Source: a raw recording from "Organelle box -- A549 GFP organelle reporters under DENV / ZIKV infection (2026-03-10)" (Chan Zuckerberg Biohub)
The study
Live A549 human lung adenocarcinoma cells, each well carrying one GFP-tagged organelle marker (NPM1, H2BC21, ACTB, SLC3A2 or G3BP1), were imaged in 3D every 6 h on a spinning-disk confocal under Dengue virus, Zika virus or no infection (two uninfected wells).

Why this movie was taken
It is one of 16 fields from Zika-virus well D4 with the SLC3A2 marker, part of a systematic collection and not chosen for any event. Left panel: GFP-tagged SLC3A2, a plasma membrane marker, as the archive's maximum projection, which may not span the full cell depth. Right panel: label-free phase of the same field, one plane, reconstructed from brightfield. 0.353 µm per pixel in the caption. Four frames, at 0, 6, 12 and 18 h after the first; filming began a few hours after virus was added, and the dose is not given. No channel shows which cells are infected. Cells can move, divide or detach unseen between frames. Fluorescence is reduced in size and shown at gamma 0.7 with fixed contrast, and the brightest parts can saturate; no correction for bleaching, drift or focus. Fields of one well may overlap and are not independent replicates. Other movies show Dengue (C4) and uninfected (A4, B4) wells.

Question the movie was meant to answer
Do the plasma membrane marker, cell shape and cell number change over 18 h in a Zika-virus-exposed well, and would any change differ from uninfected wells?

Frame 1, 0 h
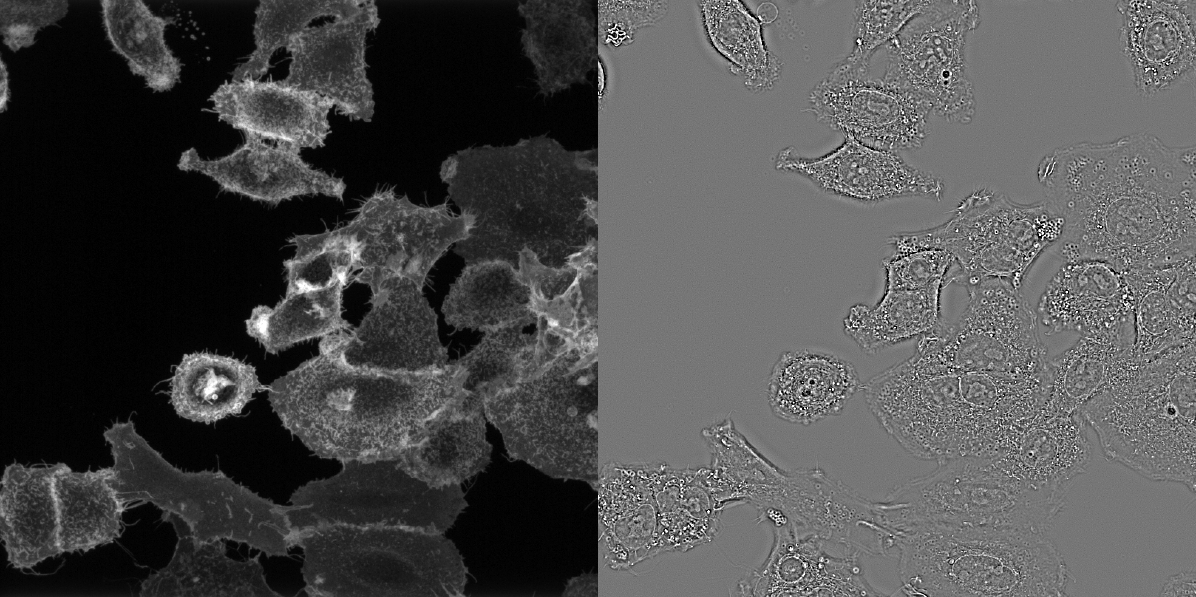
These A549 lung epithelial cells carry GFP on SLC3A2 (CD98hc), a single-pass glycoprotein. In other work it pairs with light chains such as LAT1 to bring them to the plasma membrane for amino acid exchange, and it also binds β1 integrins, linking nutrient uptake to adhesion. Zika virus enters by endocytosis, replicates on ER membranes and buds into the ER, so any effect on this marker would probably be indirect, through altered synthesis, trafficking, stress signalling or loss of adhesion.

At this point, a few hours after virus was added, the cells look adherent and largely intact. They form loose islands with open substrate between them, and many are flat, with nuclei and nucleoli visible in phase. SLC3A2 outlines fine surface protrusions, filopodia or retraction fibres at free edges, and contacts where two membranes adjoin. Dots beside one elongated cell are probably membrane left on the substrate. Marker level varies widely between neighbours, likely from differences in expression and cell thickness. One compact, rounded cell has a bright central patch, which in projection could be folded upper membrane or an internal pool; rounding alone does not show infection. Granules or vacuoles in several cells are likewise a baseline, since nothing here identifies infected cells.

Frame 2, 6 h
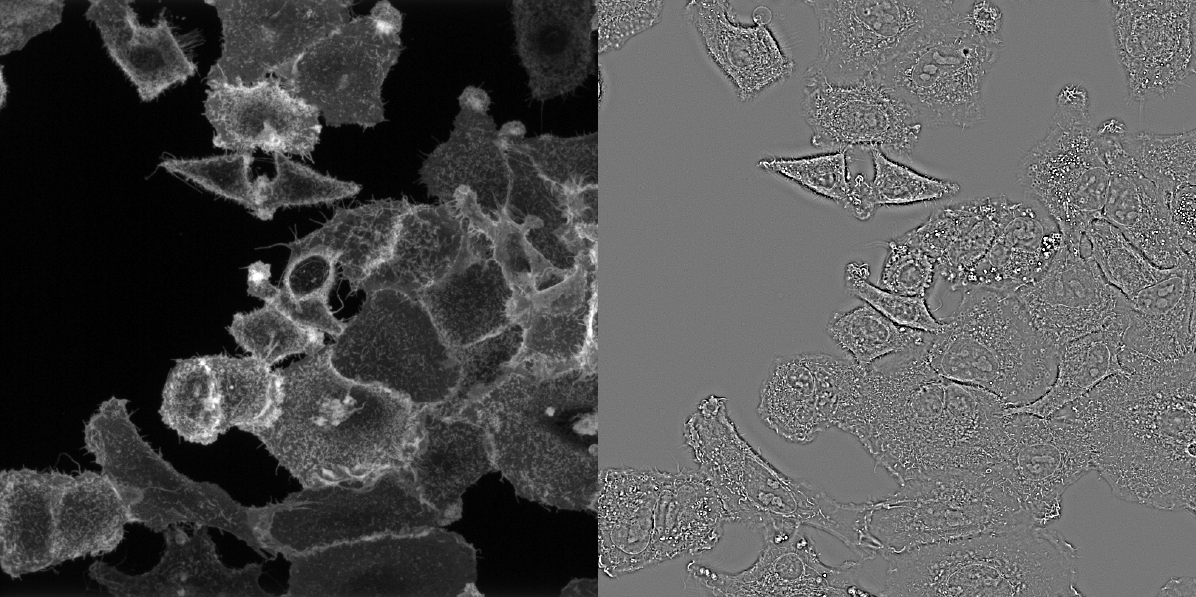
The A549 population is still adhering, spreading and apparently dividing, and cells now cover about 63% of the field, up from about 53%, with no sign of widespread cell loss. Where one spindle-shaped cell lay, two tapered cells, each with a nucleus, now meet at a narrow SLC3A2-rich lobe, most simply explained as daughters of a division completed between frames. The compact rounded cell has likewise been replaced by a closely apposed pair with bright membrane between them, and the small central edge cluster holds three cells where two were visible. A bright new border also crosses the cell above that cluster, but phase hinted at two nuclear outlines there already at 0 h, so this may be a contact building up rather than a fresh division. Migration and rearrangement could account for some of this, since mitosis itself was not caught.

The islands have tightened: the compact pair now abuts the large flat neighbour it previously touched only through thin fibres. SLC3A2 remains on the surface, marking microvillus-like texture and contacts. The large cell's central patch persists with ragged extensions, favouring folded upper membrane over an internal pool. Rounded, granular knobs at several cell ends are probably retracting tails, ruffling lobes or blebs; uninfected wells show them too. None of this identifies a Zika effect.

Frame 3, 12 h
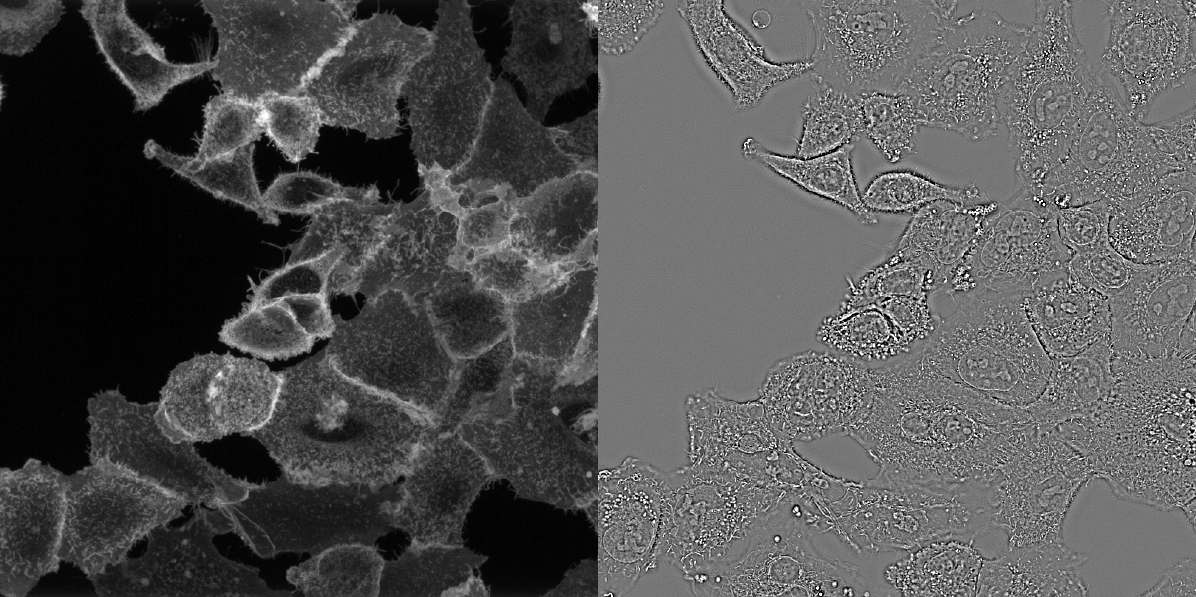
The A549 cells keep spreading, migrating and probably dividing, and the sheet gains contacts without obvious cell loss, covering about 70% of the field. The bright, ragged cell near the upper island is replaced by two smaller cells joined at an SLC3A2-rich spot, most simply daughters of an unseen division. The tapered pair beneath has not separated: its nuclei stay about 27 µm apart and the two cells still touch at a fine tip. The thick lobe that joined them is gone and one cell has rounded into a lens shape, so they have remodelled their contact while keeping it.

Toward the right, dim cells have flattened into open substrate with a long shared border, and their rounded knobs are gone where cells now cover that space. A lower cell has shortened and broadened beside long, probable retraction fibres. The small central cluster has packed into tall, tightly apposed cells whose free edges are now beaded with short, SLC3A2-positive projections or small blebs. These cells are drawing in while their neighbours spread.

SLC3A2 stays mostly on surface ridges and contacts. Phase granules or vacuoles have thickened around the nucleus of the large right-edge cell, where a bright SLC3A2 patch in a dark zone was already present. Adhesion and growth appear intact in most cells, but infection status remains unknown.

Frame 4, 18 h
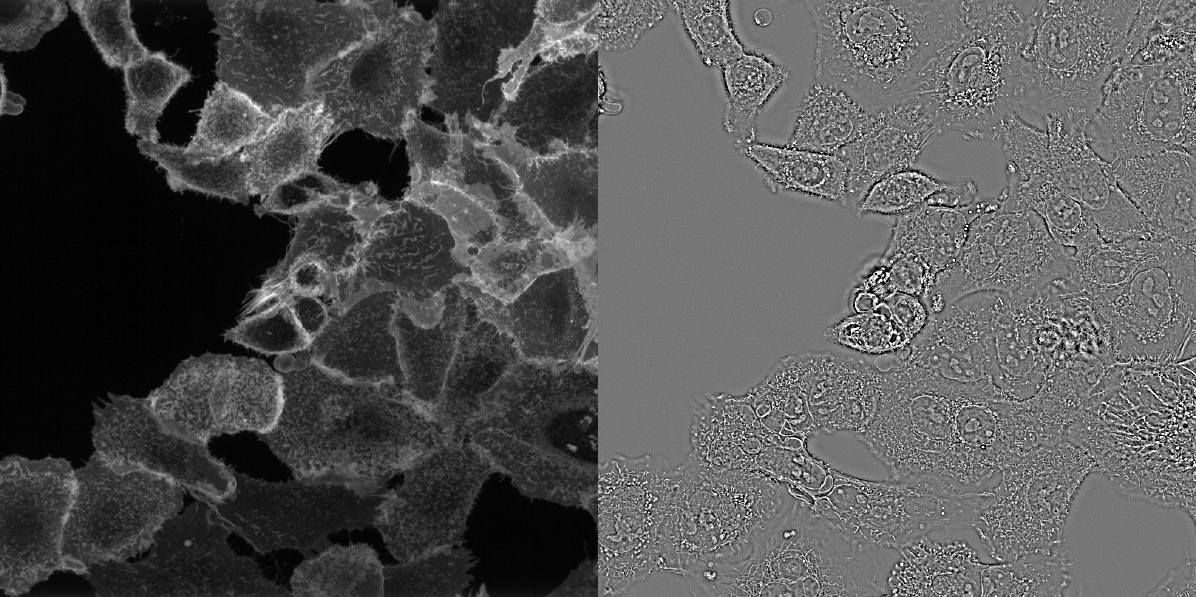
Most A549 cells stay spread and attached, but several now change internally. Clear, membrane-lined spaces about 4-6 µm across have appeared along the border between the compact pair and the cells below it, mostly without an SLC3A2 ring of their own. They may be swollen vacuoles or fluid trapped between cells. In two flat upper cells, granules and vacuoles crowd against indented nuclei, and a coarse, high-contrast mass marks one central cell. The right-edge cell, already granular around its nucleus, gains strong radial texture; the SLC3A2 spots in its dark zone were there before. In other work Zika drives ER-derived vacuolation in several cell types (PMC9555206), which would suit these cells, but osmotic or other stress could look similar.

The central edge cluster rounds further into high-contrast bodies with SLC3A2 rims, dark clefts, an 8 µm blister and a fan of probable retraction fibres. Shared by three neighbours that were drawing in at 12 h, this fits local detachment or early death better than mitosis.

Elsewhere the compact pair flattens, its bright seam fades, and the large neighbour's central patch shrinks to a faint remnant while marker level over the whole field holds steady, so bleaching is an unlikely reason. In the crowded middle, smooth SLC3A2-bright sheets are probably overlapping lamellae. Spreading has nearly stalled, with coverage rising only from about 70 to 72%. Widespread loss of cells or surface SLC3A2 is not apparent, and nothing here labels infection.

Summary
SLC3A2 (CD98hc) carries amino acid transporters to the plasma membrane and binds β1 integrins. It therefore marks the surface through which A549 cells feed, adhere and touch. At 0 h the cells formed loose islands with filopodia or retraction fibres at their free edges. By 6 h a spindle-shaped cell and a compact cell had each been replaced by an apposed pair, and another pair had appeared near the upper island by 12 h. Division is the likeliest explanation, though no mitosis was caught. The cells spread into open substrate and lengthened their shared borders, and cover rose from about 53% to 63%, 70% and then only 72% of the field. The compact pair flattened, its bright seam faded, and the large neighbour's central patch dwindled between 12 and 18 h. One small edge cluster went the other way. It held compact cells, one with a dark interior, from 0 h, had beaded margins at 12 h, and was rounded and blistered at 18 h. At 18 h vacuole-like spaces, indented nuclei and coarse internal texture also appeared in several spread cells.

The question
Cell shape changes clearly: most cells flatten and join, while the edge cluster contracts and some cells become vacuolated late. Visible nuclei rise from roughly 30 to roughly 40 by eye, through division, migration into the field, or both. Average SLC3A2 per covered area hardly changes (within about 1% between 0 and 18 h), and it stays mainly on surface and contacts. Two further Zika fields from this well changed by about 3% or less. Three uninfected fields from two wells changed by -6 to +13%, so there is no sign of a Zika-specific loss of this marker.

Two features do differ from those uninfected fields. Between 12 and 18 h the covered area grew by only 1 to 3 percentage points in the three Zika fields, against 10 to 11 in the three uninfected ones. Over the same interval coarse, high-contrast texture in phase rose in every Zika field and fell in every uninfected one. This would fit early cytopathic change; in other work Zika-infected A549 layers began to fail at about 24 h after infection at one infectious unit per cell (PMC9431523). The link stays tentative: there is one Zika well, its fields began at equal or higher cover and so had less room to spread, fields may overlap, focus is uncorrected, and no label shows infection.

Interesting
1. Clear, membrane-lined spaces appear at 18 h beside the compact pair. Similar large vacuole-like structures occur in another Zika field at 12 and 18 h and were not seen in the three uninfected fields at 18 h, although one of those had a cell full of refractile granules. Zika causes ER-derived vacuolation in HeLa cells, fibroblasts and astrocytes (PMC9555206). Confidence in a viral cause is low to moderate. Test with viral E or NS3 staining and an ER marker in matched wells.

2. The right-edge cell has granules around its nucleus from 6 h, more at 12 h, and coarse radial texture at 18 h. Its SLC3A2 patch is older and so is not tied to that change. Dengue and Zika reorganise vimentin into cage-like structures in other cells (PMC12968617), but ordinary stress could look the same. Confidence is low. Test with vimentin, tubulin and LAMP1 imaging alongside viral staining.

3. The large neighbour of the compact pair appears to hold two nuclei in all four frames, with no clear SLC3A2 border between them. It could be binucleate after failed cytokinesis, with overlapping cells as the alternative. Confidence is moderate. Test with a nuclear label, 3D stacks and frames every few minutes.

4. One central cell at 18 h carries long, wavy SLC3A2 ridges where most neighbours show dots. Microvilli may have given way to ridges or folds as tension or actin organisation changed. The pattern is clear; its cause is a guess. Test with actin and ezrin imaging and membrane-tension measurements.

